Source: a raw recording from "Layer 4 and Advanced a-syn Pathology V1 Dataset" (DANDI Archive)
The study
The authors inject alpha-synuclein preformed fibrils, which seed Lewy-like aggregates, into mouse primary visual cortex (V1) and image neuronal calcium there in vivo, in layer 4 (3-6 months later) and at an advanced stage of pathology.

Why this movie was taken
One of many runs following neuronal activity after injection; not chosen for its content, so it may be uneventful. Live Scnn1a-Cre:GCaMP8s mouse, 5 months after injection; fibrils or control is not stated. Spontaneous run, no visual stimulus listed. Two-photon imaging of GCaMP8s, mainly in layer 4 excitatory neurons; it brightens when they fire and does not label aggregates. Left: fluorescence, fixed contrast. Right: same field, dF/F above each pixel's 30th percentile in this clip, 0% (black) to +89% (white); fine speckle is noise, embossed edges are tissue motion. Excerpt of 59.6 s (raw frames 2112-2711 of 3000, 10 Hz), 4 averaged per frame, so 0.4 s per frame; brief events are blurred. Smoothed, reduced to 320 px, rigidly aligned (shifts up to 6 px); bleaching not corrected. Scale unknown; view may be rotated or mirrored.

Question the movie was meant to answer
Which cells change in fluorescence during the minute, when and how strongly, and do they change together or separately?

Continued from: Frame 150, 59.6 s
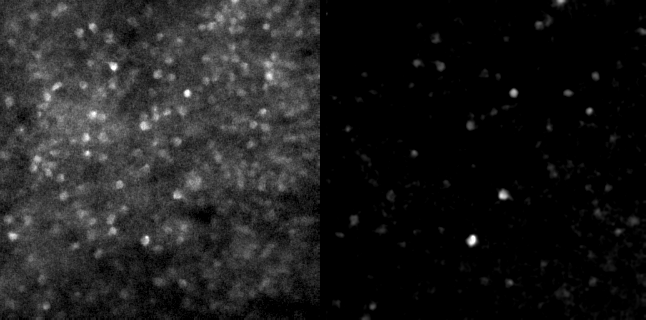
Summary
Layer 4 excitatory neurons admit calcium when they spike, and GCaMP8s reports this as somatic brightening. Recurrent and thalamic input probably drive this spontaneous firing. Throughout the minute, a small, changing set of neurons was active among many quiet ones. Early bouts overlapped or passed from cell to cell (0-12 s), though one upper-right neuron stayed active for about ten seconds. A central neuron fired from 16.4 s, slowed near 19.2 s, peaked again at 20.0 s and declined by 22.4 s. A shared bout at 22.8-23.2 s collapsed into near silence at 24.0-24.4 s. The largest set of strongly active cells, 11 to 18 at a time, followed from 25.6 to 29.2 s and quietened by 30.0 s. A smaller bout came at 31-34 s, then near silence at 35.2 s, and the central neuron restarted at 35.6 s and fired for about eight seconds. Neighbours in the left cluster switched on nearly together at 48.8-49.2 s but faded separately. After a very quiet state at 56.8-57.2 s, a few neurons restarted by 58.8 s. The neuropil haze rose and fell repeatedly, mostly while the tissue stayed sharp and in register.

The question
The movie answers this partly. Individual somata clearly change: the upper-left neuron leads at 0.0 s, the central neuron at 20.0 s and again at 48.4 s, and a lower-central neuron at 59.6 s. About 35 somata reach the top of the display, about +89% or more; half of all detected somata peak between about +38% and +70%. Strong bouts typically last about a second, and a few last around ten. Most cells follow separate courses: pairwise correlations average only about 0.05 and are no stronger for near neighbours than for distant cells. Partial co-activation stands out near 2.8-3.2 s, at 22.8-23.2 s, at 25.6-29.2 s and, locally, at 48.8-50.4 s. Field-wide changes look mostly neural, because cell outlines usually stay unchanged through them. Blur or a depth shift does accompany some (1.6-2.4, 20-22, 54.0-54.4 and 56.8 s), and blood-volume effects cannot be excluded. Exact amplitudes and spike synchrony cannot be read at 0.4 s, and no effect of fibrils can be inferred.

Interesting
1. The same central neuron is among the strongest at 16.4-22.0, 35.6-44.0 and 48.4-50.8 s, and an upper neuron is active through much of the same time. Some layer 4 cells may be persistently more excitable or better connected. Repetition is fairly certain, its cause is not. Rank cells by event rate across full sessions, then test their excitability by targeted patch recording.

2. Left-cluster neighbours start together while the haze is low (48.8-49.2 s) but fade separately. Shared input may recruit them while cell-specific inputs or excitability set duration. Confidence is moderate at best: this is one episode, and across the minute neighbours are not more correlated than distant cells. Compare neighbour correlations with shuffled data after neuropil and motion correction, and stimulate single cells optogenetically.

3. The whole field dims to about a tenth below baseline several times (24.0-24.4, 29.6-30.8, 48.8 and 56.8-57.2 s), and in the first, second and fourth dips almost all somata fall quiet with the neuropil. Withdrawal of a common drive or a drop in arousal would do this. So could altered blood volume, which changes two-photon brightness in mouse cortex without calcium (PMC12119086), or, at 56.8 s, a depth shift. The dips are clear, their cause uncertain. Record pupil and running, add a calcium-independent fluorophore, then compare dip rate between control and fibril animals.

